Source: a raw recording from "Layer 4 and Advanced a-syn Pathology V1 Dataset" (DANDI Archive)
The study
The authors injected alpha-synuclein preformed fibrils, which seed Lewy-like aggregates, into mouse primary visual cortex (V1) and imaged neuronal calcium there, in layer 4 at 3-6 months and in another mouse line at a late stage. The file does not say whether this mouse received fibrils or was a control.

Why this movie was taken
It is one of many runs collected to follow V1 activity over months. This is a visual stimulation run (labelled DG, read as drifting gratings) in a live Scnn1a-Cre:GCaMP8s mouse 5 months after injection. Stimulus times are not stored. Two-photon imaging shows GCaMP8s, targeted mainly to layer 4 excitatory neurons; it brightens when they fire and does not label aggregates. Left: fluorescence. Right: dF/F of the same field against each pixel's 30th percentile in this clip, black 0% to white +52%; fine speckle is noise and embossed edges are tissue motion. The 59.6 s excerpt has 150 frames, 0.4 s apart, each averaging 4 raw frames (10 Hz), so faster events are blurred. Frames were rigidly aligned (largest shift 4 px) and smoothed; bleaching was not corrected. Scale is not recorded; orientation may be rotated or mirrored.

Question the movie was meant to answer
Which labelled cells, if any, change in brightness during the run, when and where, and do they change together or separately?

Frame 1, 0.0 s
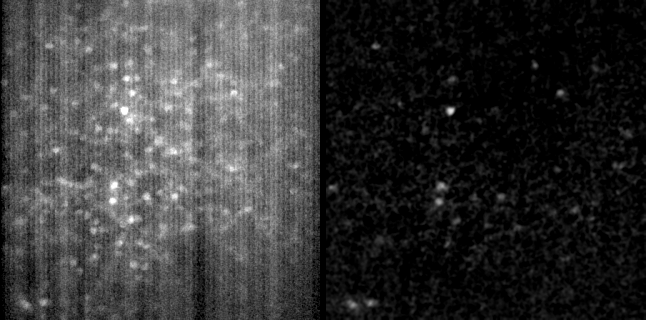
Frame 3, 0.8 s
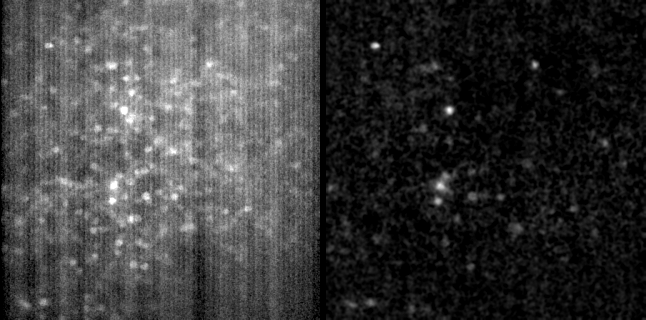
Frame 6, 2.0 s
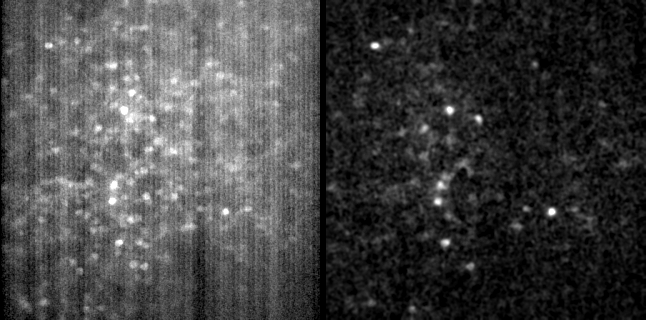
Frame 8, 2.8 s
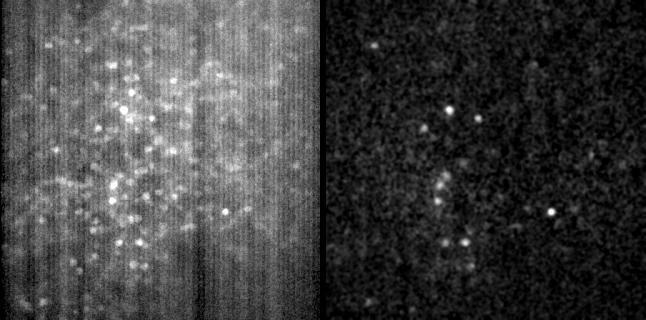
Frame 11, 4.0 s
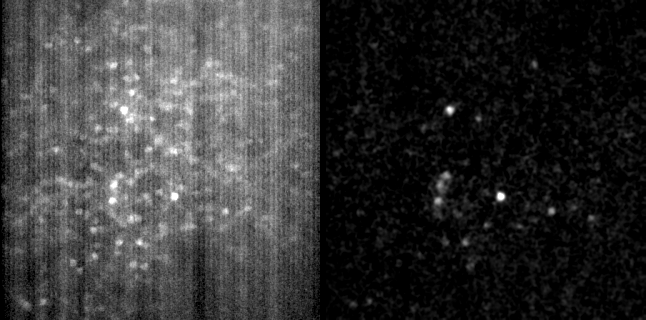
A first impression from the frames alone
A relay of single neurons, each engaged for about 7-13 s across several 4 s cycles. Seen: beneath the 4 s lifts, one or a few cells stay raised through peaks and several troughs, then drop out as others take over. The early neuron is engaged at about 0-11 s, the 14 s neuron at 7.6-16.8 s, the cell beside the dark band at 20-28.8 s (with dips), the distant pair's upper member at 28-41 s, low and outlying cells at about 45-51 s, and the upper-cluster and lower beyond-band cells at about 52-59.6 s. Established: GCaMP8s decays faster than this, so each epoch needs repeated spiking. Inference: epochs of two to three cycles suggest a slower variable than the 4 s input, such as blocks of one stimulus, slow excitability or state changes, or network persistence. The notes describe these cells one by one and do not propose a common engagement time.

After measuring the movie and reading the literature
Some V1 neurons stay active for several cycles
In this one-minute clip 14 of 105 responding spots in a mouse's visual cortex stayed bright for 7 s or longer, outlasting a 4 s stimulus-like rhythm, but there was no typical duration and no hand-over from cell to cell, and a run without stimulation in another mouse showed similar persistence.

The cause cannot be tested here: there is no stimulus log, no behaviour and no spontaneous run of this mouse.

What is seen is partly what the first reader described. All nine cells checked stay raised for at least 7 s: the early cell from 0 to 11.2 s, the 14 s cell from 7.6 to 17.6 s, the cell beside the dark band from 20 to 29.6 s, the pair's upper member for 20 s, others from about 45 s. They are compact somata in a well-registered movie. But they were picked: of 105 responding ROIs only 14 have any epoch of 7 s or longer, and 68 engage more than once. The typical cell's autocorrelation has a half-width of 1.6 s.

The title claim fails. Counts of epoch durations fall away with no clear mode at 7-13 s. A relay would keep the number of active cells steady, with starts matching stops. That number swings from 5 to 37 of 74, far more than in shifted traces, and starts and stops avoid each other (r=-0.53).

Some persistence is genuine. With a null that keeps each cell's inferred input, noise and decay but permutes the 4 s cycles, 49 of 74 cells carry activity into the next cycle above all null repeats (5.7 expected). Decay matters: the apparent half-decay is about 2 s, against roughly 200 ms published for jGCaMP8s, and assuming a 3 s decay constant leaves 29 of 74. Clipping is not the whole story, since 20 of 60 little-clipped cells remain. In the same mouse a month later nothing remains beyond chance (12 of 143). Repeated spiking is thus an inference for a minority of cells in this session.

The reader's suggestion of a slower variable is open. Against stimulus order as the main cause, the spontaneous run has equal carry-over and similar durations, and cycle patterns do not recur significantly. For it, the 4 s rhythm leads in every grating run, most cells are partly locked to it (median trough share 0.29-0.36), and two cells start together near 10, 26 and 45 s.

Processing could have helped to produce the appearance: averaging four raw frames merges separate bursts, the display clips bright cells, the within-clip baseline hides activity outlasting the clip, and a 60 s excerpt of a 150 s run cuts three of the nine epochs and holds too few repeats of any stimulus. The nearest opened work already shows co-active groups in V1 with and without gratings and slow fluctuation in cortical slices. Treatment is unknown, so nothing bears on synuclein.

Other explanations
1. Stimulus order (repeated or neighbouring gratings favouring the same cells): about 25% as main cause. For: a 4.0 s component holds 64% of detrended whole-field power here and leads in all five DG runs but not the spontaneous one; most cells are partly locked; outlying and pair-lower cells start together near 10, 26 and 45 s. Against: no significant recurrence of cycle patterns at lags 2-12 in this movie (lag 2 p=0.062); equal persistence without stimulation.
2. Calcium kinetics plus clipping: about 15% as main cause, and a real contributor. Median apparent half-decay 2.0 s, fastest 1.2 s, against about 200 ms quoted for jGCaMP8s in mouse brain, so the reader's 'GCaMP8s decays faster than this' cannot be applied unchecked. A half-decay of 2.0 s is a decay constant near 3 s; at 3 s the excess is 29 of 74 cells, so kinetics alone falls short here but suffices in the same mouse at 6 months.
3. Relay with a common 7-13 s engagement time: about 2%. Contradicted by checks.
4. Motion, focus or bleaching: about 3%. Residual shift <=0.7 px, abrupt onsets, neighbouring cells differ. Axial movement was not measured.
5. Synuclein pathology: not testable; treatment unknown.

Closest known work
Nearest opened: PMC8376248 (passages): awake mouse V1 layer 2/3 ensembles in spontaneous and grating-evoked activity, with ensemble duration entering a robustness score. Same: co-active groups in both conditions. Differs: layer 2/3, stability over weeks; no engagement-time measurement in the passages read. Left as new: only a count of long epochs in layer-4-targeted cells in one clip.
PMC5766587 (passages): spontaneous firing in mouse S1 slices fluctuates from milliseconds to tens of seconds, with co-active and anti-correlated groups. Same: slow fluctuation without stimulus. Differs: slice, S1, electrodes.
PMC8643497 (passages): awake PFF-seeded mice, GCaMP6s in S1 layer 2/3 at 10 Hz; hyperreactivity and unchanged transient kinetics. Differs: area, layer; no multi-second durations in the passages read.
PMC10060165 (passages): jGCaMP8s, V1 gratings; about 200 ms half-decay in mouse brain. Decay here looks slower.
PMC8397750 (abstract only): sparse episodic V1 responses with variable gain; natural movies, weeks.

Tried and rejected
Circular shifts of each trace for durations: they preserve durations, so cycle permutation was used; circular shifts were kept for between-cell timing. The first kinetic simulation used fixed noise, blocks not aligned to the cycle and decay no longer than 2.5 s; a check replaces it with per-cell noise, cycle-aligned blocks and decay up to 3 s, and weakened the effect. Only 12 null repeats per cell were run, so counts, not single-cell p values, are given. Ordering cells by peak time gives a relay-like diagonal, but sorting does this to almost any data. Neuropil factors 0.5, 0.8 and 1.0 barely change epoch durations. Periodic recurrence was sought to 12 cycles; none significant here beyond lag 1. A first autocorrelation script failed and was rerun: mean autocorrelation is already down to 0.11 at 6 s in this movie, median half-width 1.6 s, which goes against long engagement being typical.

